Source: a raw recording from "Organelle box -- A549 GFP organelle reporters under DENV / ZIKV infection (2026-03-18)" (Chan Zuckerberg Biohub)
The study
Live A549 human lung adenocarcinoma cells, each well carrying one GFP-tagged organelle marker, were imaged in 3D every 6 h on a spinning-disk confocal, either uninfected (two wells) or infected with dengue or Zika virus.

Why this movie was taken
It is one of 9 dengue fields (well C4) with this marker; 9 Zika fields (D4) and 17 uninfected fields (A4, B4) share its layout and fixed contrast. It was not chosen for what it shows. Left: GFP-ATG101, a marker for autophagosome formation sites, as a maximum projection that may not span the whole cell depth, reduced in size, gamma 0.7; the brightest parts can saturate. Right: label-free phase, one plane, of the same field. 0.353 µm per pixel. Only 4 frames, at 0, 6, 12 and 18 h after the first; filming began a few hours after virus was added, exact delay and dose not given. No channel reports which cells are infected. Cells can move, divide or detach unseen between frames. No correction for bleaching, drift or focus was added. Fields of one well may overlap and are not independent replicates.

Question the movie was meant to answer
Does the amount or distribution of the ATG101 signal, or the shape or number of the cells, change over 18 h in a dengue-exposed well, and would any change differ from uninfected wells?

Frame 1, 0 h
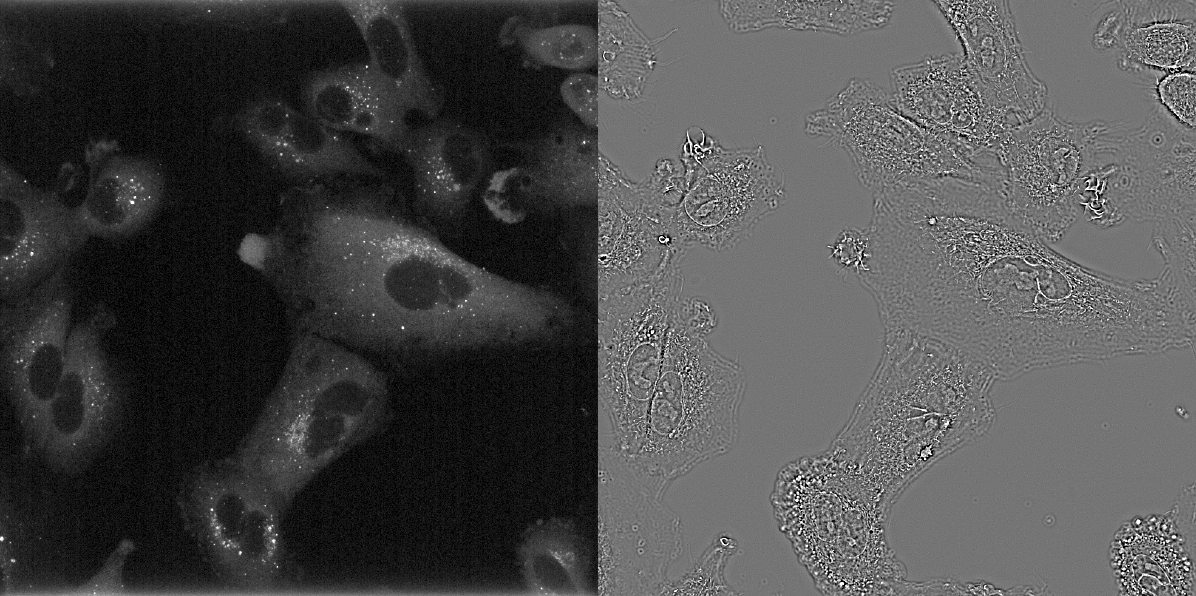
Autophagy is how these lung cancer cells enclose cytoplasm in a new double membrane and send it to lysosomes. ATG101 acts at the first step: it pairs with ATG13 in the ULK1 complex, which in other cells is largely cytosolic when nutrients are plentiful and gathers briefly at ER-associated sites when an autophagosome starts. Diffuse GFP therefore probably reports the free pool, and puncta are candidate initiation sites. Dengue virus replicates on remodelled ER and, in other work, both exploits autophagy for lipid [PMC3185800] and blocks its ER-clearing arm [PMC13392929], so the experiment asks whether this machinery shifts as infection proceeds.

At this early point the cells are mostly spread and attached, with ATG101 filling the cytoplasm and largely excluded from nuclei. Most cells also hold puncta, often crowded beside the nucleus; the largest cell, whose nucleus is lobed or double, has a dense juxtanuclear cluster plus scattered spots. That position also suits lysosomes, so some puncta could be tagged protein already delivered there, aggregates or autofluorescence. A few bright, ruffled masses at cell edges may be retracting protrusions or dying-cell remnants. Two cells toward the lower border already carry rims of small blebs around intact nuclei; such cells also occur in the uninfected wells, so blebbing is not by itself a dengue sign. Cells vary widely, and with no infection marker and virus already present for hours, none of this can be assigned to dengue; it is only a starting point.

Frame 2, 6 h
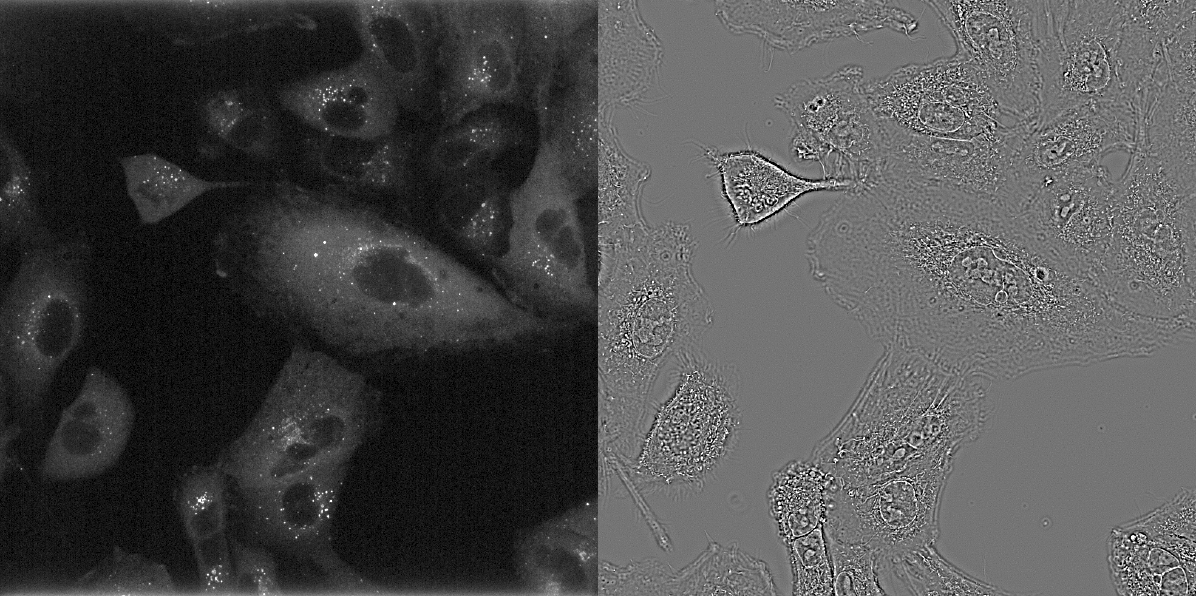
One cell is dividing: it has pulled in to a compact, thick body with a long tail and fine retraction fibres, and ATG101 now floods its interior except for a bar about 12 µm long. A nucleus would leave a round gap; a bar is what condensed chromosomes at metaphase leave once the nuclear envelope is gone, and cells in an uninfected well show it too. About twenty puncta remain in this cell. In other cells ATG13, the partner of ATG101, stays at a forming autophagosome for only about 3 min and initiation is repressed throughout mitosis [PMC7138195]. Some of these puncta are therefore probably not live initiation sites, but longer-lived structures such as lysosomal tag or aggregates.

The largest cell has spread a broad lamella where a bright mass sat at its edge; that mass and the ruffled one near its upper neighbours are gone or much reduced, so they were resorbed, shed or carried off. Its dense juxtanuclear cluster has thinned to a sparse band, with roughly 40% fewer bright puncta across the cell, while its diffuse signal remains. Turnover, dispersal or a shift in imaged depth could do this. Neighbours keep compact clusters and the number of puncta in the whole field is unchanged, so there is no general rise or loss, and nothing here can be assigned to dengue. More cells crowd beside the large cell, by migration, division or both, unseen between frames.

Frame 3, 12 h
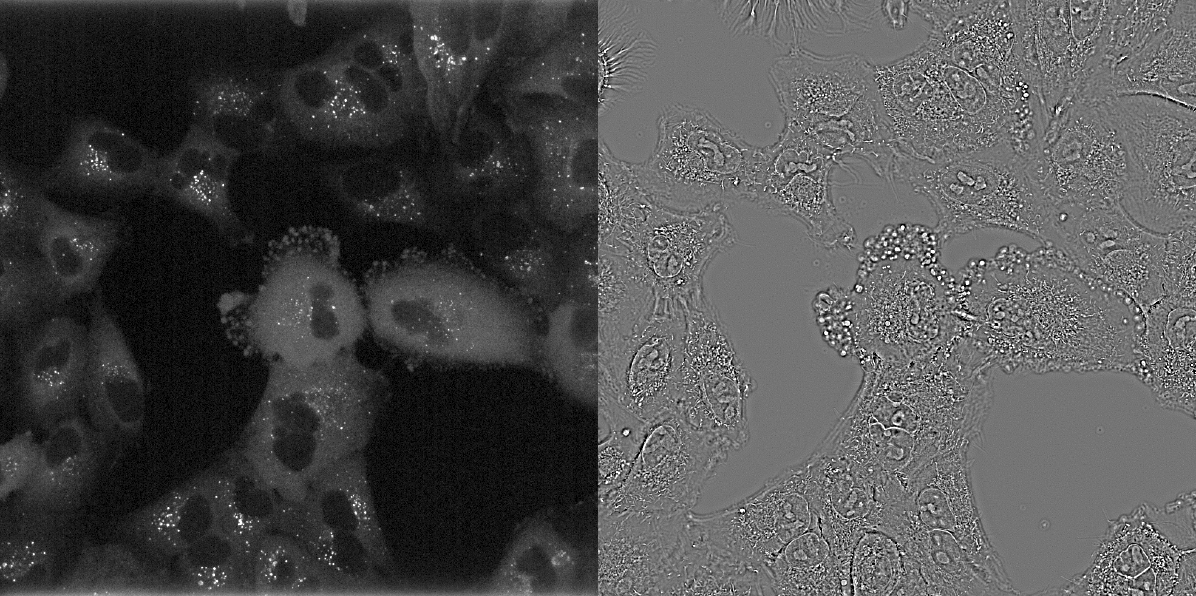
The large cell has probably divided. Where it lay, two cells now sit side by side, one about 1.5 times larger than the other, joined only at a narrow contact and filled with the strong diffuse ATG101 that most neighbours lack. Their summed signal is within about a tenth of the parent's, although their combined footprint is about a third smaller, as expected if one cell's pool was shared between two more compact daughters. Both have re-formed nuclei that exclude the tag, so mitosis itself would be over. Blebs crowd their free edges, as when daughters respread and cytoplasmic pressure lifts membrane off a weak actin cortex. The blebs carry diffuse ATG101 but few puncta. Early apoptosis or virus-induced damage could also bleb, but both cells remain attached with uncondensed nuclei.

Each putative daughter holds scattered small puncta near its nucleus, so both a free pool and punctate structures were inherited or rebuilt. The tailed, apparently mitotic cell is gone; two spread cells linked by a thin bridge occupy its area, each with a nucleus and a compact cluster of puncta, so they may be its daughters, although neither could be followed between frames. More cells now fill the field, through division, migration or both. Most others keep juxtanuclear clusters, including one lying between adjacent nuclei. Puncta in the field have increased by nearly half, but the detected spots include some blebs and there are more cells, so this need not mean more puncta per cell.

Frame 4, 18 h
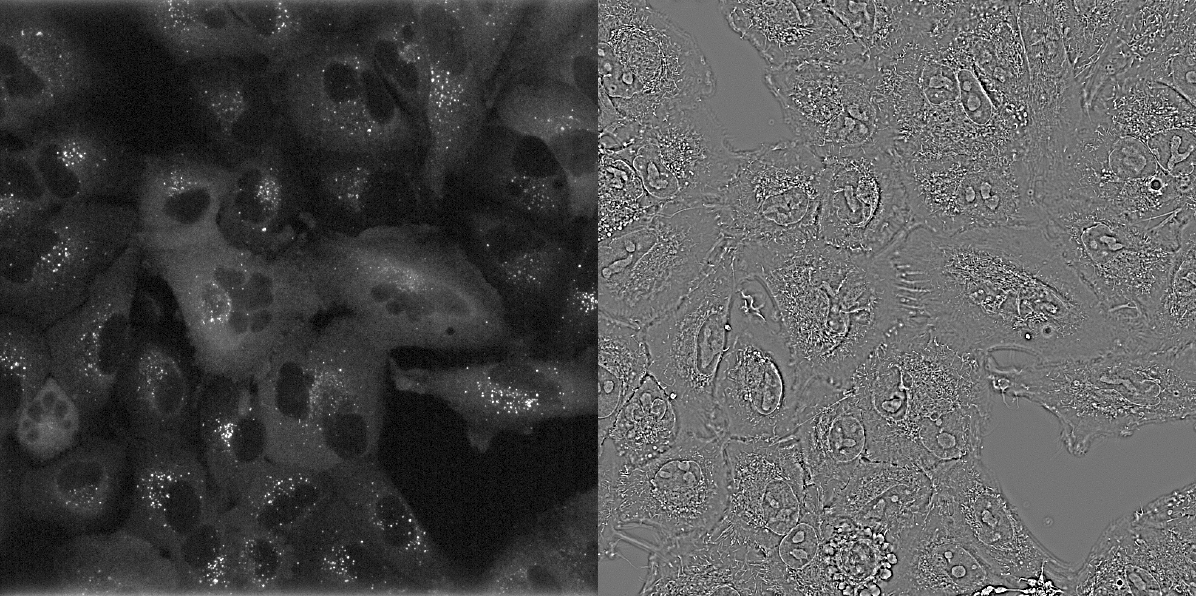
The two putative daughters have survived and respread. Their blebs are gone, their cytoplasm has flattened into broad sheets, and fine processes line the margin between them. This weakens apoptosis as the explanation for the blebbing and favours recovery after division. Their diffuse ATG101 is about 30% dimmer, while their combined footprint has grown by about a fifth and their summed signal has barely fallen, so the same pool probably occupies flatter cells and little protein has been lost. Thinning dims a maximum projection only where the cell is thinner than the optical section; slight bleaching could contribute. Puncta have drawn into a juxtanuclear patch in each cell, perhaps as the centrosomal region reassembled.

One daughter now has several tag-free lobes, and the other's nuclear region is also lobed. Phase shows folds across the nuclear region without clear vacuole rims, which favours a multilobed nucleus, as uneven chromosome segregation from an abnormal parent could leave. A small cell elsewhere has separate rounded compartments, some with nucleolus-like bodies inside, so they are probably nuclear fragments or micronuclei; uninfected wells contain similar cells.

Cells now cover about 94% of the field, up from about 65% at the start, while one cell at the lower edge blebs around a visible nucleus, from respreading or early death. Countable nuclei rose from about 17 to 38, and bright puncta rose with them, staying near ten per nucleus. This field therefore shows growth without a clear ATG101 shift per cell, and three uninfected fields fill in similarly.

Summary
Autophagy starts when the ULK1 complex, which includes ATG101, gathers at ER-associated sites. Diffuse GFP-ATG101 probably reports the free cytosolic pool, and puncta are candidate initiation sites, though lysosomal or aggregated tag could look similar.

At 0 h, spread cells held both forms, with puncta often crowded beside the nucleus, and two cells were already blebbing. By 6 h, one cell had retracted around a bar-shaped, metaphase-like gap in the tag yet kept its puncta; the largest cell had lost much of its dense juxtanuclear cluster but kept its diffuse pool. By 12 h, two strongly diffuse cells with blebbing edges occupied the large cell's place, together holding nearly the parent's signal, so it had probably divided unseen. By 18 h, both had lost their blebs and respread, with puncta gathered beside multilobed tag-free regions; this favours recovery over apoptosis. Their dimmer diffuse signal probably reflects the same pool spread through flatter cells, although bleaching could contribute.

Meanwhile, the population filled much of the open space through division, migration or both. Most cells kept clustered puncta, and one cell at the lower edge was blebbing at 18 h.

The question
The movie answers this partly. Countable nuclei roughly doubled, from about 17 to 38, and cell cover rose from about 65% to 94%. Three uninfected fields went from 59–67% to 88–90%, so growth here is not visibly held back. Shape changes most in the large cell and its putative daughters (6, 12 and 18 h). ATG101 shows no clear change per cell: bright puncta doubled with the nuclei, staying near ten per nucleus, and juxtanuclear clusters persist in all four frames. Bright puncta per area of cell cover rose from about 7 to 10 per 1,000 µm², but from a low start to values also seen in an uninfected field at 18 h; two other dengue fields changed little. Counts are approximate, and fields in a well are not independent. The movie cannot say whether dengue matters: it has no infection marker and no pre-virus frame. A modest effect, or one confined to a few infected cells, could be missed.

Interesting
1. The largest cell, with a lobed or double nucleus at 0 h, apparently gave two daughters with lobed tag-free regions by 18 h. It may have been polyploid and missegregated chromosomes. Division is likely; missegregation is uncertain. A DNA label imaged every few minutes, in infected and uninfected wells, would test both.

2. The apparently mitotic cell at 6 h keeps about twenty ATG101 puncta, and a similar cell in an uninfected well keeps its own. In other cells, ATG13 stays at a forming autophagosome for about 3 min and initiation is repressed in mitosis [PMC7138195]. Many puncta may therefore be lysosomal tag or aggregates, which would weaken ATG101 puncta as a readout of autophagy here. Mitosis is likely; what the puncta are is not known. Minute-scale imaging with a DNA label, LC3 and LAMP1 co-labelling, ULK1 inhibition and untagged controls would test this.

3. A small cell at the left side at 18 h contains several round tag-free compartments, some with nucleolus-like bodies, so micronuclei or a fragmented nucleus fit better than vacuoles. Zika virus causes ER-derived vacuoles in other work [PMC6971992], but uninfected wells here contain similar cells, so a link to dengue is not supported. DNA and ER labels plus viral NS3 staining, with counts in uninfected wells, would test it.

